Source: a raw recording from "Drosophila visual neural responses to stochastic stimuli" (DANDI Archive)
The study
The authors alter ion channel expression in single cell types of the fruit fly's motion-detection circuit, and ask how the timing of excitatory and inhibitory inputs sets the speed tuning of the direction-selective T4 and T5 cells. Mi1 is an excitatory medulla input to T4.

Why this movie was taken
It is one of many recordings of Mi1 activity during visual stimulation, in control flies and in flies overexpressing the potassium channel slowpoke in Mi1. This is a slowpoke fly (female, living), optic lobe. Single grey panel: GCaMP6f in Mi1, brighter when calcium rises. The clip is an excerpt (raw frames 9775-10554 of 11576) of 59.69 s, 195 frames, each averaging 4 raw frames (about 0.31 s), so faster changes are blurred. Times assume 13 Hz; the file's series header says 3 Hz, taken as an error. Stimulus identity and times are not stored; scale is not recorded. Frames appear already motion-corrected (black margins and jumps possible), lightly smoothed, enlarged 2x, with fixed contrast, no bleaching correction and possibly rotated or mirrored. Horizontal stripes or uniform flicker are probably stray stimulus light. The clip was not chosen for its content and may be uneventful.

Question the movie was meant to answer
Does Mi1 fluorescence change during the session, where and with what time course?

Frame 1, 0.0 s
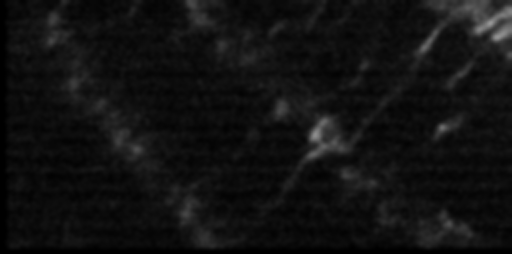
The system is the array of Mi1 neurons in the fly's medulla, where each visual column contains one Mi1. Known anatomy places the cell body outside the neuropil, with an axon running inward through arbors near layers M1, M5 and M9-10. Photoreceptors signal through L1, whose glutamate inhibits Mi1, so a brightness increase reduces L1 output and depolarises Mi1. Mi1 then releases acetylcholine onto T4 dendrites in M10. Slowpoke is a calcium-activated potassium channel, and its overexpression should hasten repolarisation and perhaps shorten Mi1 responses, shifting T4's speed tuning. GCaMP6f reports the calcium that accompanies this depolarisation, though more slowly than voltage.

Here the Mi1 arbors form two roughly parallel, beaded bands, with brighter processes at one corner, and thin axons cross between layers. The corner processes are probably distal (near M1), the middle band M5 and the faint far band M9-10, the output level. One axon can be followed from the corner to a bright, looped arbor in the middle band and some way beyond. Most terminals, including those in the close-up, are dim, consistent with low calcium. The brighter column could have more calcium, but more indicator or better focus would look the same in one frame, so this is only a starting point.

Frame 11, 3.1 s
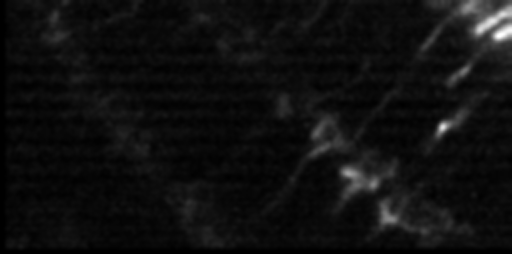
Calcium is now rising in some Mi1 columns and falling in others, as expected if each column follows light at its own point in the visual field. Beside the looped arbor, two neighbouring arbors in the probable M5 band brighten in turn. The farther one builds from about 0.9 to 2.2 s and then holds, while the nearer one climbs mainly after 2.2 s and is brightest now. Distal processes and a short axon segment heading toward these arbors brighten late too, so depolarisation has probably spread through whole cells. Brightening probably reduced L1's glutamatergic inhibition there.

The looped arbor instead fades, with a partial rebound near 2.2 s, and the probable M9-10 band dims early, suggesting falling calcium there. Opposite changes rule out a uniform light or gain shift, though a tilted focal drift could contribute. The staggered order might reflect a moving or locally varying stimulus. Without stimulus times or a control fly, these seconds-long rises say nothing about slowpoke.

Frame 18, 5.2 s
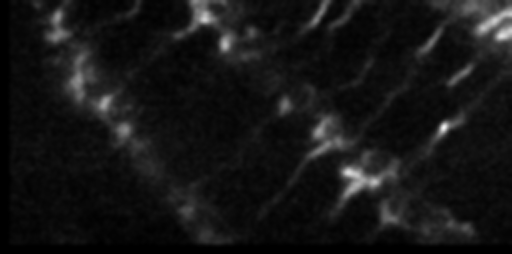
Calcium is now rising in the Mi1 output layer for the first time, and column by column. At 3.4 s most arbors are dim. By 3.7 s one M5 arbor and one patch of the probable M9-10 band have brightened within the same 0.3 s sample. A faint axon leaves this M5 arbor toward the output band, so they may belong to one cell depolarising along its length. Adjacent output terminals follow mainly from 4.6 to 5.2 s, as does the next M5 arbor. Stimulation reaching neighbouring columns in turn would explain this order, although different response delays could too.

The brighter neighbour of the looped arbor climbs steadily from 3.4 s, while the farther arbor fades. A broader rise begins at 5.2 s, when the loop, the compact M5 arbor and most output terminals brighten together. The stray-light stripes present from the start weaken at 4.9 s and are gone by 5.2 s, so a change of stimulus may have triggered it, though a focus change may add to the sharpening. Rising terminal calcium should increase acetylcholine release onto T4, which is not imaged here.

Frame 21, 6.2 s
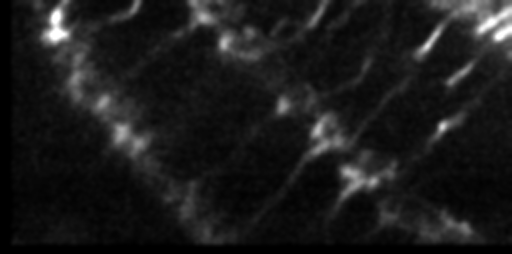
Calcium is now climbing through most of the Mi1 output layer, fastest at the two ends of the stretch that responded earlier. The terminal at the far end rises by 5.5 s, changes little to 5.8 s, then jumps to the display limit by 6.2 s, so its true size is hidden; a thin process running toward that part of the layer brightens too. On the other side, terminals in the middle of the layer climb steadily, one of them almost doubling from 5.2 to 6.2 s. The earlier-active terminals between them dip slightly by 5.8 s and then recover. The M5 arbor that began rising late last time fills out alongside them, while the earlier-responding one is already near its plateau.

Rises on both sides of the earlier-active columns weaken the idea of a single one-way sweep; a patterned stimulus, or a shared stimulus with different delays, fits better. Nearer the corner, the looped and compact arbors brighten further, a distal axon segment strengthens, but the loop's brighter neighbour declines. That mixture argues against a shared gain change, though focus may contribute locally. The active terminals probably release more acetylcholine onto T4.

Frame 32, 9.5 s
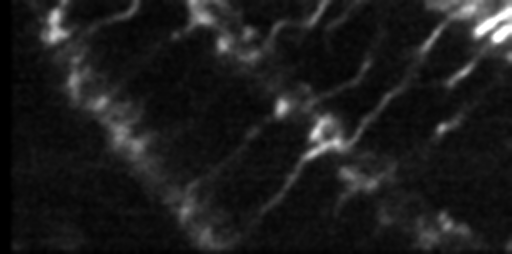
The Mi1 column with the looped M5 arbor is probably raising its calcium along its length, while its brighter neighbour falls. The axon on both sides of the loop brightens, mostly by 7.4 s, then holds with small dips, and the stretch distal to the arbor is strongest at 9.5 s. The output terminals near where this axon arrives rise as well. The neighbour fades unevenly, with a brief rebound near 8.9 s. Reduced L1 inhibition in one column and renewed inhibition in the next could explain this.

Axons of several columns also become crisper, and sharpness alternates between samples, so a small focus shift could contribute. The clearer view traces the axon of the compact M5 arbor to the output layer, supporting the assignment of these layers to single columnar cells.

Among output terminals, the previously active middle group holds until about 8.3 s, then fades by 8.9 s, and the far-end terminal also weakens, while near-end terminals stay strong. Falling calcium would reduce acetylcholine release onto T4 in those columns only.

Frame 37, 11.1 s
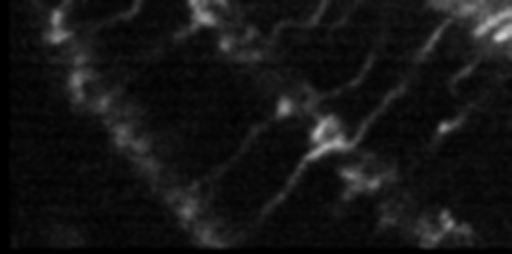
Calcium is probably falling across much of the Mi1 array, with columns out of step. The distal processes drop below the display limit, mainly after 10.2 s, and the short axon segment beside them fades steadily. The middle output terminals weaken mostly between 10.2 and 10.8 s and stay dim, consistent with renewed L1 inhibition and less acetylcholine release onto T4.

Other Mi1 compartments differ: a bead on a neighbouring axon and the arbor beside the loop brighten to about 10.5 s, then decline. That brief opposite change argues against gain or bleaching alone. The looped arbor loses less than a fifth of its brightness while its distal axon dims more from about 10.2 s, so either calcium clears faster from the thin axon or the axon is leaving the focal plane.

Stripes, absent since 5.2 s while the array was active, return at 10.2 s, as the middle terminals begin their steep fall. This suggests that a change of stimulus withdrew the drive. The far-end terminal had already been weakening, however, so the stripes do not date every response, and they cannot reveal slowpoke's effect.

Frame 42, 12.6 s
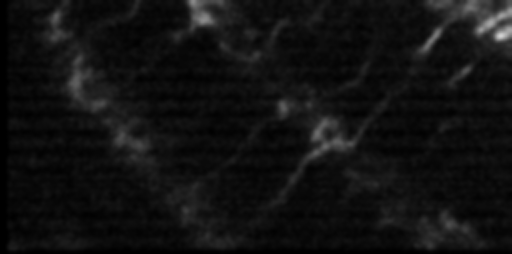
Calcium is probably falling through nearly the whole Mi1 array, most completely in the column next to the looped arbor. Its M5 arbor and the bead on a nearby axon weaken from about 11.4 s, drop steeply around 12.0 s and are close to background by 12.6 s. Their shared timing suggests one cell; near 5 s, when both were bright, a faint axon could be followed from the bead to this arbor. A fade over about a second fits GCaMP6f reporting the end of depolarisation as L1 inhibition returns.

The looped, edge and compact arbors lose roughly a third of their brightness over the same 1.5 s, and both the near-end and far-end output terminals weaken by about 40%, while the far M5 arbor and some middle terminals hold better. Acetylcholine release onto T4 has probably dropped broadly, with a few columns lagging.

The looped cell's axon behaves unevenly: the distal stretch brightens from 12.3 s while the stretch nearer the loop fades, and a thin process emerges elsewhere in M5, so a tilted focal shift contributes. The stripes that returned at 10.2 s persist throughout this decline.

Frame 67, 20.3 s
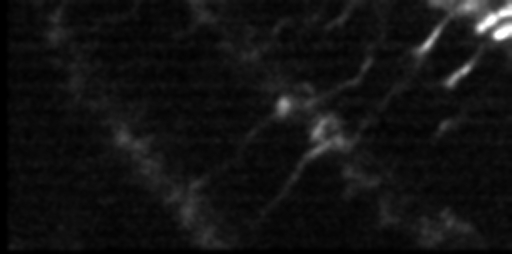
Calcium first sinks in most Mi1 columns to about 14.5 s, then rises again in part of the array. The far M5 arbor roughly doubles between 14.8 and 15.4 s, and the output terminals nearest its axon brighten with it, as one cell would. Both then fade to near background by 20 s. Middle output terminals join at 15.4 s. The stripes vanish at 15.1 s, as they did at the broad rise near 5 s, so the same change of stimulus probably relieves L1 inhibition, this time in fewer columns.

The column of the compact M5 arbor behaves differently. It is dim at 13.8 s and climbs unevenly, with peaks near 17 and 19.1 s and a dip at 17.8 s. Its axon stands out on both sides, and the output terminals where it arrives brighten too, so acetylcholine release onto T4 there probably rises.

Opposite trends in these two cells argue against gain or bleaching, though tilted focal drift could add to them. The distal processes touch the display limit at 17.2 and 19.1 s, hiding their peaks, and nearby axon segments dip between these times, so part of the fluctuation is shared.

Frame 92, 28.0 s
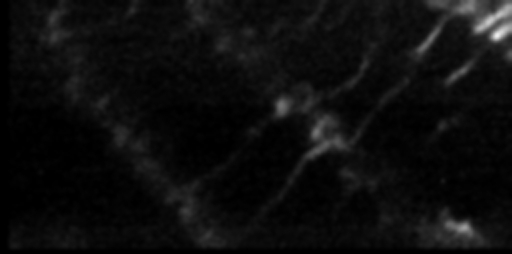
Calcium probably rises and falls in successive groups of Mi1 columns. The M5 arbor beside the edge arbor brightens by 21.2 s, and the next arbor toward the loop follows by 22.8 s. The axon bead peaks with this second arbor, and both are dim by 28.0 s. Repeating their earlier shared behaviour, this strengthens the idea that they belong to one cell. M5 arbors beyond the compact one and far-side output terminals then brighten to about 25.5 s, and the edge arbor rises through 28.0 s beside dim neighbours. Local changes in L1 inhibition fit this order.

Stripes are present from 20.0 to 24.9 s, so the first two of these responses show that single columns can be driven in that phase as well. The compact arbor, which sinks while stripes are present, starts to recover as they vanish and is clearly brighter by 25.2 s, with most of the rest of the array still weak; the looped arbor follows from 26.8 s.

Focus remains a rival for thin axons: the looped cell's axon nearly vanishes near its arbor from 22.2 to 24.0 s while its distal stretch is bright to 22.8 s.

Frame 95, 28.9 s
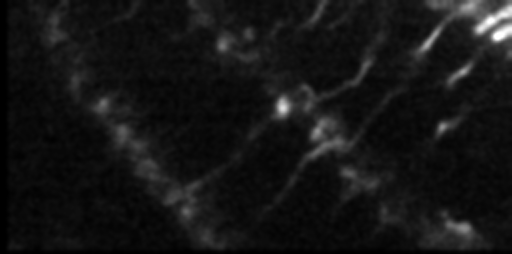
Calcium probably rises across many Mi1 columns together, after a dip at 28.0 to 28.3 s. The compact M5 arbor dims at 28.3 s, then climbs to its brightest so far by 28.9 s, more than doubling in 0.6 s, and its axon becomes clear on both sides, down to more distinct output terminals. The distal processes return to the display limit, and an M5 arbor beyond the compact one emerges at 28.9 s. A broad reduction in L1 inhibition could do this and would increase acetylcholine release onto T4. The faint light over tissue without label also climbs through these samples, so a brightening of the stimulus could be the common trigger, although it adds only a little to the arbors directly.

A return of tissue to the focal plane is a further explanation, because fine structure sharpens widely and the looped cell's axon stays fainter near its arbor.

The axon bead rises steadily from its low at 28.0 s, while the M5 arbor beside the loop does the same. This further shared rise strengthens their assignment to one cell. The edge arbor changes little, and the looped arbor rises only at 28.9 s.

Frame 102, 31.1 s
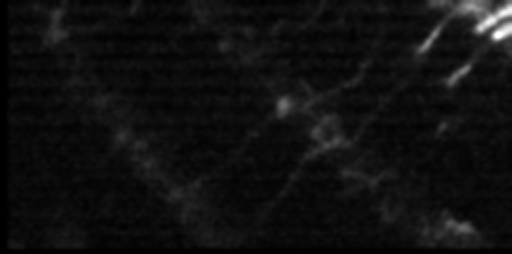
Calcium is probably falling across most of the Mi1 array, in two steps. The compact M5 arbor fades first, mainly from 28.9 to 29.5 s, and the axon bead weakens too. The looped arbor and its axon move the opposite way, strengthening to 29.5-30.2 s. Then, between 30.2 and 30.5 s, the M5 arbors beyond the compact one and the edge arbor drop together. Output terminals fade through 31.1 s, when the looped cell is dim as well. Renewed L1 inhibition reaching many columns could do this and would lower acetylcholine release onto T4.

The distal processes dip at 29.8 s but are near the display limit again by 31.1 s, and the short axon segment beside them stays bright, so neither bleaching nor a uniform gain loss explains the decline. A tilted focal shift still could, although the looped arbor keeps its outline as it dims. Stripes return at 30.2 s, ten seconds after their return at 20.0 s and twenty after that at 10.2 s, and the second step of the decline follows within 0.3 s. The regular spacing suggests a repeating stimulus, although the first step came before it.

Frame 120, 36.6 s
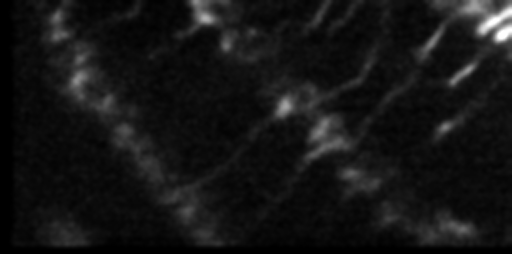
Calcium in the Mi1 array probably recovers from the decline, first in separate columns and then more broadly. Most arbors are very dim at 32.0 s. The looped arbor, the M5 arbor beside it and the axon bead then brighten by 32.9 s; the loop slips back while the other two hold to 33.8 s, another shared rise that again suggests one cell. On the far side, an M5 arbor and its neighbouring output terminals brighten briefly near 34.5 s. All of these sink again at 35.1 s, before a rise across almost the whole array from 35.4 to 36.6 s. Local, then wider, relief from L1 inhibition fits this order and would raise acetylcholine release onto T4.

Stripes disappear by 35.4 s, just before the broad rise, as near 5 and 15 s, so a change of stimulus is a likely cause. The rise begins before the tissue shifts, near 36.6 s, so refocusing probably affects only its last step, including the sharper compact axon. At 35.7 s the distal processes dip while the far side brightens, which argues against gain alone.

A diffuse structure just beyond the output layer about triples in brightness from 32.0 to 34.5 s, then fades as the array rises; its identity is unclear.

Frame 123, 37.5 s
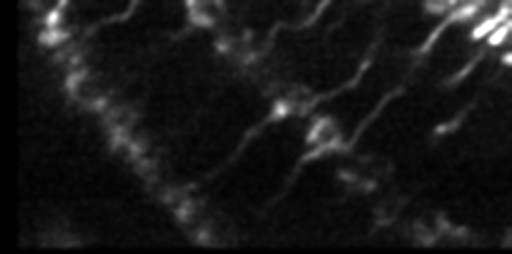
Calcium probably continues to rise in one Mi1 output terminal at the far end of the layer. It climbs at each sample from 36.6 to 37.5 s, more than doubling and reaching the display limit, while the thin process running toward it brightens too. This resembles the pairing near 6.2 s, so the two may belong to one cell. Relief from L1 inhibition in that column fits, and would locally increase acetylcholine release onto T4.

Many other compartments dip at 36.9 s, peak at 37.2 s and ease by 37.5 s; the loop, the compact arbor, the axon bead and the M5 arbor beside the loop all take part. Faint background light follows the same course, so this shared pulse may reflect a change in stimulus light.

The tissue also moves through the imaging plane. The looped cell's axon sharpens on both sides of its arbor, and a winding axon now reaches the M5 arbors beyond the compact one. The compact arbor's axon sharpens near the arbor but fades where it meets the output layer, which one cell-wide calcium change would not readily produce. The short axon segment drops at 36.9 s as another distal process enters at the field edge, so that change may be focal too.

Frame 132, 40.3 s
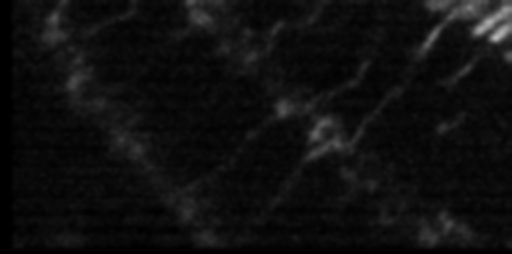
Calcium probably falls first in separate Mi1 columns, then across nearly the whole array. The far-end output terminal starts dimming by 37.8 s, with a partial rebound at 39.1 s. The axon bead and the M5 arbor beside the loop climb to 39.1 s, then both fade clearly by 39.4 s. This repeated shared timing again suggests one cell. The compact arbor dips and largely recovers by 40.0 s, and the middle output terminals hold to 39.7 s, so columns are still out of step.

Between 40.0 and 40.3 s, arbors, axons and output terminals drop together by about a quarter to a half, and even the distal processes, spared near 30.5 s, dim. Renewed L1 inhibition across the array could do this and would reduce acetylcholine release onto T4. The faint background light changes much less and the looped cell stays recognisable, so neither a loss of detected light nor defocus explains the fall well.

Stripes return at 40.0 s, one sample before this drop and ten seconds after their return at 30.2 s. The link between stripes and falling calcium is therefore now strong, although it remains an association.

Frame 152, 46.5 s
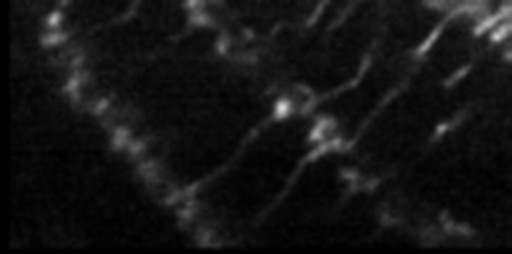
Calcium in the Mi1 array probably keeps falling, then recovers column by column before rising broadly. M5 arbors and output terminals sink unevenly to near background by 44.3 s. The distal processes strengthen only partly, to about 44.0 s, and weaken again.

The compact arbor leads the recovery: from 45.2 s it brightens with its axon and the middle output terminals. The bead and the M5 arbor beside the loop are weak then, but both rise by 46.5 s, again as one cell might. The looped cell, far M5 arbors and most output terminals join them. Relief from L1 inhibition would raise acetylcholine release onto T4. The first rises come before any clear shift of the tissue, so refocusing alone does not account for them.

Stripes fade at 45.2 s, ten seconds after their previous disappearance and in the same sample as the first rises, strengthening a link to a repeating stimulus. The faint background light has about the same average with and without stripes, but varies more from sample to sample without them. Steady light would let Mi1's response decay, whereas light fluctuating about the same mean could drive repeated ON responses and raise calcium. This reading is a guess.

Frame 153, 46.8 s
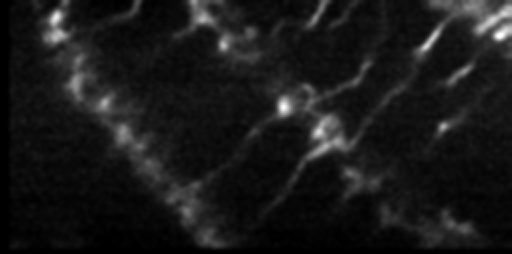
Calcium probably keeps rising through the Mi1 array, extending the broad recovery. Within this single 0.3 s sample nearly every M5 arbor, axon and output terminal brightens. The gain is largest in the far-side output terminals, several of which rise by about a quarter to two thirds, and in the M5 arbors beyond the compact one; the looped arbor rises by about a third. The axon bead and the M5 arbor beside the loop rise too, by a modest amount. Continued relief from L1 inhibition would explain this and would raise acetylcholine release onto T4 across many columns.

Refocusing may add to it. The tissue shifts slightly, the far terminals become more sharply outlined, and the looped cell's axon loses its bend near the distal processes even as it strengthens nearer its arbor. The faint background light rises in the same sample as well, so a brighter moment of the stimulus could be driving the cells; light adding directly to the image is too weak to account for the size of the change.

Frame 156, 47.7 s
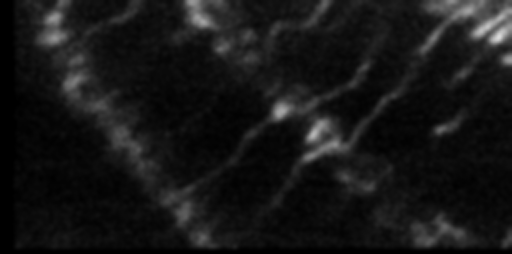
Calcium in most of the Mi1 array probably reaches a plateau here, while the far M5 arbor still climbs until 47.4 s. A shared dimming follows in the last 0.3 s. The tissue also moves through the imaging plane: a distal process enters at the field edge from 47.1 s, and the winding axon to the M5 arbors beyond the compact one is clear by 47.4 s. The compact cell's axon can be followed all the way to the output layer from 47.1 s, although its arbor weakens by 47.7 s.

At 47.7 s the short axon segment, axon bead, distal processes, edge arbor and nearly all output terminals fade together. The far M5 arbor fades least. The faint background light falls by a similar fraction in the same sample, so a brief loss of light is a serious explanation. Renewed L1 inhibition could contribute, lowering acetylcholine release onto T4, but one sample cannot establish it.

The same field-edge process and winding axon appeared near 37 s as the short segment dimmed, so that plane has probably returned. The bead and the M5 arbor beside the loop change shape as they dim, so this is weak evidence that they share a cell.

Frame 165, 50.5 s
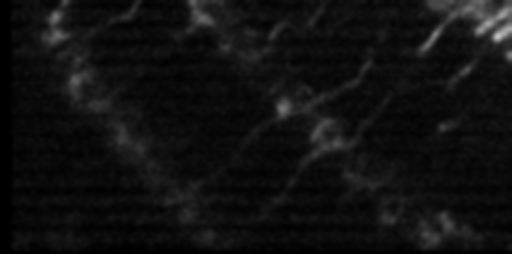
Calcium in the Mi1 array probably falls in two steps separated by a partial, fluctuating recovery. The compact and looped arbors are strong at 48.0 s, so the dimming in the previous note was not a sustained response. Both then drop by 48.6 s, along with far M5 arbors and far-end output terminals. Most arbors rebound at 48.9 s and stay at intermediate levels to 50.2 s. Then, within one sample, nearly the whole array falls: the compact arbor and middle output terminals lose about 40% and the distal processes about a third. Renewed L1 inhibition could explain this and would lower acetylcholine release onto T4.

The edge arbor loses little, and the background light dims much less than the cells, so uniform light loss is a poor explanation. Focus still contributes to the axons: the looped cell's middle stretch nearly disappears while a more distal stretch remains visible.

Stripes return at 50.2 s, one sample before the large fall and ten seconds after their last return, as at 40.0 s. The smaller decline at 48.6 s precedes them, so it needs another cause, such as the changing light within the stripe-free phase or movement of the tissue.

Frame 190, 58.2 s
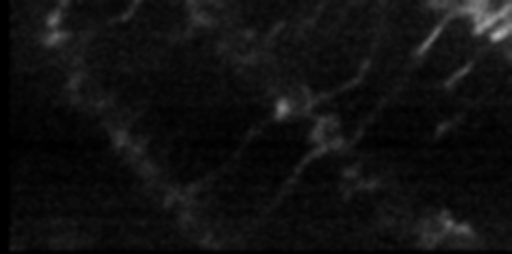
Calcium in the Mi1 array probably keeps falling to a trough, then recovers broadly before the columns diverge again. The compact M5 arbor drops by 51.7 s, and far-side arbors and output terminals sink to near background by 54.2 s. The axon bead and the M5 arbor beside the loop have already brightened slightly by then, ahead of the rest, again suggesting one cell. From 55.4 s the output layer, far M5 arbors and compact cell rise, with the latter's axon visible to its terminals. The far M5 arbor and its output terminals peak by 56.6 s and have lost about half by 58.2 s. The compact arbor and bead peak later, near 57.5 s, before they too dim by 58.2 s.

Relief from L1 inhibition, then column-specific input, fits this and would vary acetylcholine release onto T4. Focus may contribute, but the tissue shifts little here and cannot easily explain the repetition: stripes vanish at about 55.1 s, and a rise again follows their loss, as near 5, 35 and 45 s, and more locally near 15 and 25 s. A stimulus alternating about every five seconds is now very likely, though its content is unknown; without a control fly, slowpoke's effect stays unknown.

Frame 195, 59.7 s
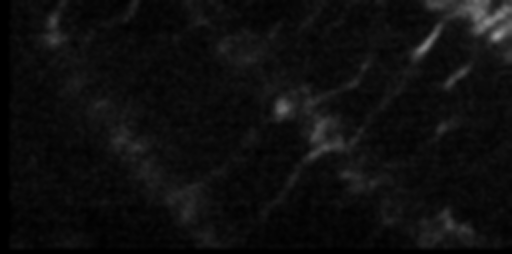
The Mi1 array probably undergoes a brief, shared rise and fall. After a dip at 58.5 s, the looped and compact arbors, the axon bead, the distal processes and the near-end output terminals all brighten by 58.8 s; the looped and compact arbors about double. Most hold to 59.1 s and fade by 59.7 s. A short relief from L1 inhibition could do this, and GCaMP6f is fast enough to follow it. The faint background light also rises at 58.8 s and falls by 59.4 s, so a bright moment in the stimulus may be the trigger. However, the looped cell's axon becomes continuous and then breaks up again, much as near 28 s, so movement through the focal plane could explain the pulse as well.

The edge arbor and far-end terminal join the dimming without a comparable rise, so a uniform gain change alone does not fit. The stripes are still absent, as expected about five seconds after their loss at 55.1 s.

Across the clip, Mi1 fluorescence does change, locally over about one to several seconds and, in most columns, in step with a ten-second alternation of the stray light. Stimulus records and a control fly are needed to test slowpoke's effect.

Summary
Mi1 neurons carry brightness signals through the medulla, one per visual column. Light reduces L1's glutamatergic inhibition, so Mi1 depolarises, its calcium rises and it releases acetylcholine onto T4; GABAergic inhibition also helps to shape ON responses (PMC6845231). GCaMP6f reports only the calcium; L1, transmitter release and T4 were not imaged.

Stray light follows a regular cycle through the whole clip: about five seconds with stripes, then five without, six times from 0 s. Most of the array follows it. Calcium rises when stripes vanish near 5, 35, 45 and 55 s, in part of the array near 15 s and chiefly in the compact cell near 25 s. It falls when they return, most sharply near 40 and 50 s.

Single columns add their own responses. The arbor two columns from the loop brightened at 1-3 and 21-23 s while stripes were present, and the arbor beside the loop faded with a nearby axon bead near 12 s. A brief shared rise near 58.8 s faded by 59.7 s.

A stimulus alternating every five seconds, with local inputs on top, probably explains this pattern. Tissue moving through focus altered thin axons, so not every brightening is calcium.

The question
The movie answers this largely. Mi1 fluorescence changes in M5 arbors, output terminals, axons and distal processes. Local changes last about one to several seconds; the array-wide cycle lasts ten. Without stripes, the compact arbor and the middle output terminals average nearly twice their brightness with stripes; 8.3 s against 3.4 s and 46.8 s against 44.3 s show this well. The distal processes, the arbor beside the loop, the next arbor and the bead do not follow the cycle reliably.

Opposite changes in neighbouring columns rule out bleaching or gain alone. The rises near 35 and 45 s begin before the tissue shifts, so focus does not start them. Focal drift still prevents exact amplitudes, the display limit hides some peaks, and 0.3 s averaging blurs onsets. The same cycle, with brighter Mi1 when stripes are absent, appears in two other slowpoke flies. The one control recording with clear stripes is too dim to compare, so slowpoke's effect cannot be judged.

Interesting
1. Calcium falls while stripes are present, yet they do not mark brighter light: the background averages the same with and without them, but fluctuates about three times as much without. Steady light in one phase and flickering light in the other would explain this, since an ON cell can respond to each increase while steady light lets it adapt. Confidence is high for the cycle, moderate for this reading. Sample-by-sample links between light and calcium are weak here. Aligning the stimulus record with unaveraged frames would test it.

2. Distal processes stayed bright with stripes present, near 20-25 and 32-35 s, while M5 and output compartments dimmed. Calcium may be regulated separately within Mi1, or these processes may belong to other cells or focal depths. Confidence is low. Volumetric imaging of sparsely labelled Mi1 with a calcium-insensitive red marker could decide.

3. The axon bead and the M5 arbor beside the loop rise and fall together even after the array's shared signal is removed (correlation about 0.85), and a faint axon joins them near 5 s. Similar pairs link the compact, looped and far M5 arbors to output terminals. These are probably single columnar cells with their own receptive fields. Confidence is fairly high for the bead pair. Single-cell tracing and receptive-field mapping would test this.

